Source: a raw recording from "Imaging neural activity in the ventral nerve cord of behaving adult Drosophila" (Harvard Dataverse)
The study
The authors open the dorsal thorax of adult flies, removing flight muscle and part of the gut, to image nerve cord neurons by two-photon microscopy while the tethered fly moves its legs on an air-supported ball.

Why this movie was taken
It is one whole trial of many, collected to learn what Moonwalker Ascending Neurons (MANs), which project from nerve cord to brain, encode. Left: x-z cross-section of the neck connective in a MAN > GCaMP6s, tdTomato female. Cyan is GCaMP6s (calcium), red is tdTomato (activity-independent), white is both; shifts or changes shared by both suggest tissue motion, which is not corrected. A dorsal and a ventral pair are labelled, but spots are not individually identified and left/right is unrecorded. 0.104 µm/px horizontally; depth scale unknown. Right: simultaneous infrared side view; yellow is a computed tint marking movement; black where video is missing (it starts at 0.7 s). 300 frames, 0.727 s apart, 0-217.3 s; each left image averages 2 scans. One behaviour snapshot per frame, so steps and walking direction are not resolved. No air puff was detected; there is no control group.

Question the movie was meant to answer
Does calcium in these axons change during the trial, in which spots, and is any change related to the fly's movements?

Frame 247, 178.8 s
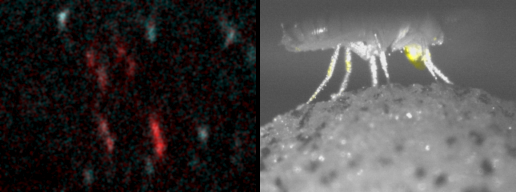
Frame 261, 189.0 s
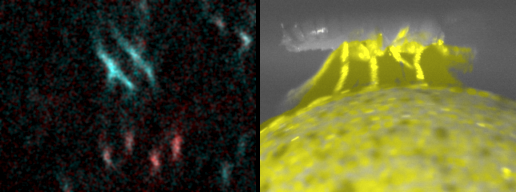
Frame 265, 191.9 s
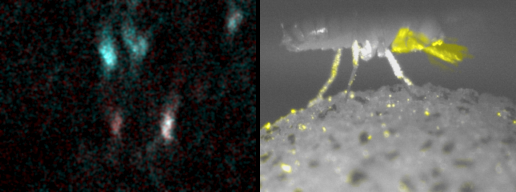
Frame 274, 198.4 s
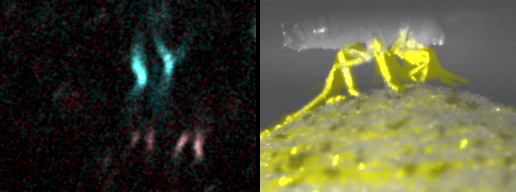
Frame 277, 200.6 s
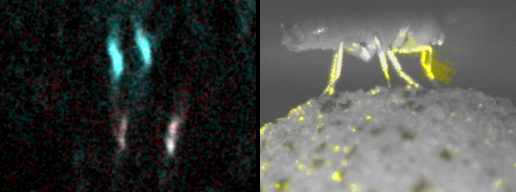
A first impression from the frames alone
An unusually large connective jolt immediately precedes a strong joint upper-pair bout. Seen: at 186.0 s each lower axon appears twice, and the displacement clearly exceeds the spacing between the two axons and includes a depth shift. A thin, nearly horizontal streak crosses the upper profiles, as expected if tissue moved sideways very quickly during a few scan lines. The ball is slow and the forelegs are flexed close together. The upper pair is tdTomato-dominated then, but GCaMP6s dominates both axons by 187.5 s (earlier note) and at 189.0 s. The connective also jumped at 95.2 s, shortly before the brief bout at 97.4 s. Inference: a sudden postural strain, stumble or whole-body contraction may excite the upper MANs, or the same command may cause both. Jumps at 12.4 s and 135.9 s without a bout show the relation is not obligatory.

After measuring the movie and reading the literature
Nerve-bundle jolts coincide with moonwalker-neuron activity rises
In two of three flies, sudden lurches of the neck nerve bundle tended to coincide with activity rises in the upper pair of labelled axons (weakly in this movie, strongly in another fly), perhaps because both accompany pushing on the ball, which is known to go with this activity but could not be seen here.

Two things could not be tested: whether the fly pushed on the ball (no usable push readout), and whether the jolt or the calcium comes first (0.73 s frames). Cause and mechanism are therefore inference.

The event is real. At 186 s the two averaged scans place the same axons 8.1 um apart sideways, more than the 5 um between the lower axons, the second largest separation of 300 frames. The upper GCaMP/tdTomato log2 ratio is low until frame 256 (-1.45), begins to change in the jolt frame (-0.57) and reaches +1.23 two frames later, while the lower pair hardly changes over those frames. 'Immediately precedes' should read 'coincides within a frame'.

Does it generalise? In this movie, weakly. Ten of 19 upper-pair onsets carry a top-decile jolt where 3.8 are expected from frames matched for baseline and movement (p 0.025); without this event it is 9 of 18 (p 0.048). A second jolt measure is not significant (p 0.20), and the forward test falls short: 6 of 12 jolts are followed by a rise against 19 of 77 other frames (p 0.075). Clear jolts at frames 252 and 187 have none. In fly 2 the relation is strong in both trials: 10 of 15 and 9 of 16 onsets against about one expected, both measures and the forward test significant. Fly 3 is split: its strongest onsets show no excess on one measure and a clear one on the other, and its jolts do not predict rises (1 of 5). Falls in ratio carry no excess of jolts in any movie.

Averaging two scans creates the doubled axons, which is how the jolt is seen; it could blur the ratio in a jolt frame. Steady-state jolt frames are biased by at most 0.13 log2 units, far less than the 2.3-unit rise here, which also outlasts the jolt.

The likeliest explanation is ordinary. The source paper reports that dorsal MAN events occur when flies extend all six legs to push down on the ball, and a later survey again finds that MANs encode pushing. A forceful push should displace the opened connective, so jolt and calcium may be two consequences of one action. Leg posture at frames 257-259 is compatible with a forceful posture change but does not show a push. Strain exciting the axons is not excluded, and not favoured.

What is left as new is small: connective displacement, which the papers I opened treat as a nuisance in the passages read, tends to mark rises of these axons, strongly in one fly, weakly in this one, and inconsistently in the third.

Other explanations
1. Strain or proprioceptive input from the jolt excites dMANs, about 8%. For: jolts sit at lag -1 to 0. Against: frames 252 and 187 (60 and 55 px) have no rise; onsets at frames 95, 114 and 225 have almost no jolt (ranks 0.10, 0.01, 0.13). The decisive test, imposed displacement, cannot be run.
2. Motor command or dMAN activity first, movement second, about 10%. For: the rise is already visible in the jolt frame. Against: no rise in frames 254-256. 0.73 s frames and GCaMP6s kinetics leave it open.
3. Chance, or both tracking vigorous movement in general, about 14%. For: p weakens to 0.025-0.048 under stricter matching in the main movie, the spread measure and the forward test are not significant, and fly 3 is split. Against: fly 2, two trials, two measures.
4. Motion, focus or averaging artefact in the ratio, about 3%. Steady-state jolt frames have a log2 ratio biased by +0.07 (main), +0.02, +0.13 and -0.07 in the four movies (n 6, 22, 8, 6), against the 2.3-unit rise here. The lower pair does not jump with it and the rise outlasts the jolt. Red in the upper pair rises too, by bleed-through or thresholding, too little to explain it.

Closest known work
Nearest: PMC6197219 (source; opened in passages). Same line, dataset and dMAN signal; links events to six-leg pushing and ball rotation. Left as new: only that connective displacement tends to coincide with the rises.
PMC10076225 (opened, passages): MANs encode pushing and backward walking more prominently in its mean dF/F analysis, with weaker forward walking; connective axons show large movement-related translation. Displacement is not related to activity in the passages read.
PMC9411199 (opened, passages): connective recordings suffer large inter-frame translations and deformations, which are registered away. No MANs in those passages.
PMC13009157 (search result only, not opened): leg hair-plate limit detectors; a lead, not a test.

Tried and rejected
Ball height as a push readout: too noisy. Upper ratio by a simple threshold mask: contaminated by other structures in quiet frames 214-250; replaced by a fit-placed mask, then a fixed region. Some small onsets (frames 225, 241) fall in that quiet stretch and may be spurious; keeping only onsets above 1 log2 unit gives 5 of 7 with a top-decile jolt (1.6 expected), p 0.012, or 4 of 6, p 0.042, without this event; spread p 0.17 and 0.34. Circular-shift p values of 0.004 cover 11 lags uncorrected, would be about 0.04 corrected, and are not significant in fly 3. In fly 3 an earlier matched comparison of jolt-triggered ratio change was significant but small (+0.20, p 0.0004), against its null forward test. Movies were not pooled, because two share a fly.

